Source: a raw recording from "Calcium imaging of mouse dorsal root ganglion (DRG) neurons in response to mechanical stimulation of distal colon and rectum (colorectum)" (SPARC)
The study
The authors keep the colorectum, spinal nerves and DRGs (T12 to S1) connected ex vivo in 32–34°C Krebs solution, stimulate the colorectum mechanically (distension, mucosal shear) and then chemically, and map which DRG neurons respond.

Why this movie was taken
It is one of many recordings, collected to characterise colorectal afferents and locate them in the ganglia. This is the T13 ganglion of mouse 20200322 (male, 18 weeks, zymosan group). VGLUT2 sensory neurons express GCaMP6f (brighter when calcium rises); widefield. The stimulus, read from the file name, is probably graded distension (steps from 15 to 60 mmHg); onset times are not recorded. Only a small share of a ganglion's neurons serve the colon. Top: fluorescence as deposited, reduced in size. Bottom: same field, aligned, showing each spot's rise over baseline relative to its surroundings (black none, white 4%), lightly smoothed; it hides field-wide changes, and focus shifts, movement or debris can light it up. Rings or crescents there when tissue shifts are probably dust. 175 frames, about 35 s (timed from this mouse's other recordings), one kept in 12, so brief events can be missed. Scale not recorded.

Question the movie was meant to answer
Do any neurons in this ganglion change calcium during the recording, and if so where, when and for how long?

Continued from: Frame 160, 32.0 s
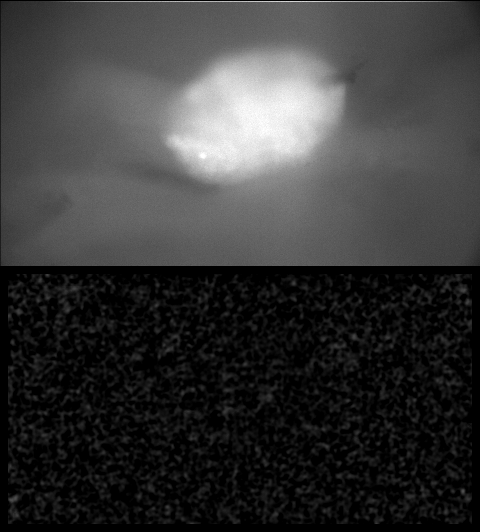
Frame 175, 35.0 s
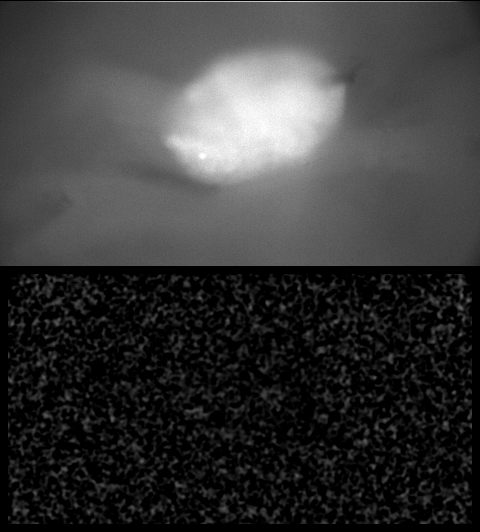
The ganglion's neurons end the recording at or close to rest. The faint mid-ganglion patch does not strengthen after 32.0 s; it sinks into the noise and only a trace flickers there at 35.0 s, so a renewed response is not supported. A weak, diffuse haze by the notch is just visible from about 33.4 to 34.6 s, but it lies several soma widths from the first neuron, and similar patches at the field's corners make a calcium rise doubtful. The coarser grain at 35.0 s covers the whole field, so it is noise rather than recruitment.

Over the 35 s, then, four neurons probably responded: one near the notch, raised from the start and cleared by about 3.4 s; a deeper one from about 0.8 to 5.4 s; a small one beside the brilliant point, in bouts up to about 13 s; and one mid-ganglion, from about 23.3 to 28 s. All four sites also respond in this ganglion's fluid-shear recording. Such sparse activity would suit a small visceral supply at T13. None followed the three clear, growing displacements of the tissue after 14 s, so spontaneous firing is at least as likely as a stretch response.

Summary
Sensory neurons in the T13 ganglion signal through axons that run to the body and the spinal cord. Spikes reaching a soma open calcium channels, so GCaMP6f brightens; pumps and exchangers then restore baseline. Here most of the ganglion stayed quiet and about four neurons changed. One near the notch already held raised calcium at 0.0 s, stayed high to about 1.2 s and cleared by 3.4 s. A weaker, deeper cell was active from about 0.8 to 5.4 s, peaking at 4.0 s. A small cell beside the brilliant point was active longest: high from 1.4 to 4.0 s, low near 6 s, high again near 9 to 10 s, weakly at 12.3 s, and silent from 13.3 s apart from traces near the noise. A mid-ganglion neuron rose from 23.3 s, peaked near 25.1 s and faded by about 28 s. The tissue was also displaced in held, growing steps (about 14.7 to 17.7, 19.5 to 24.1 and 25.9 to 30.6 s), which lit up dust. By 35.0 s the neurons were at or near rest.

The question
Mostly answered. Four neurons probably changed calcium, at the places and times above, and a fifth, broad patch inside the far margin (5.6 to 8 s) is uncertain. The same four sites also respond in this ganglion's fluid-shear recording, where the tissue does not shift, so they are unlikely to be movement artefacts. The deeper and mid-ganglion cells are neighbours, more than one soma width apart. The first onset is missing, movement blurs the mid-ganglion ending, and brief events between kept frames may be lost. Pressure was not recorded, but similar held displacements occur in this ganglion's other distension recording and not in its shear recordings, so they probably mark pressure steps. No neuron followed them, so nothing shows that distension drove any of the four.

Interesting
1. The largest displacements recruited no cell. In the pelvic pathway, low-threshold muscular afferents respond to all four distension pressures and high-threshold ones to 30 mmHg and above (PMC6513768); none of the four cells shows either pattern. They may not be stretch-sensitive, or may supply another organ. I am fairly sure of the mismatch, less that the displacements mark pressure. Logging pressure while imaging, and retrograde tracing from the colon, would test this.

2. The four sites were active in both the distension and the shear recordings. In the shear recording three of them rose together near 13 s, which could be a mucosal response, while their activity here could be spontaneous. Confidence is high that the sites recur, low in the cause. Long unstimulated recordings, then repeated shear alone, would separate the two.

3. The mid-ganglion neuron began late in one displacement, peaked after the release and fell as the next, larger one began. It could signal unloading of the gut wall, or the overlap may be chance; I favour chance, with low confidence, since it happened once. Repeating single pressure steps of different lengths would show whether its firing follows the release.

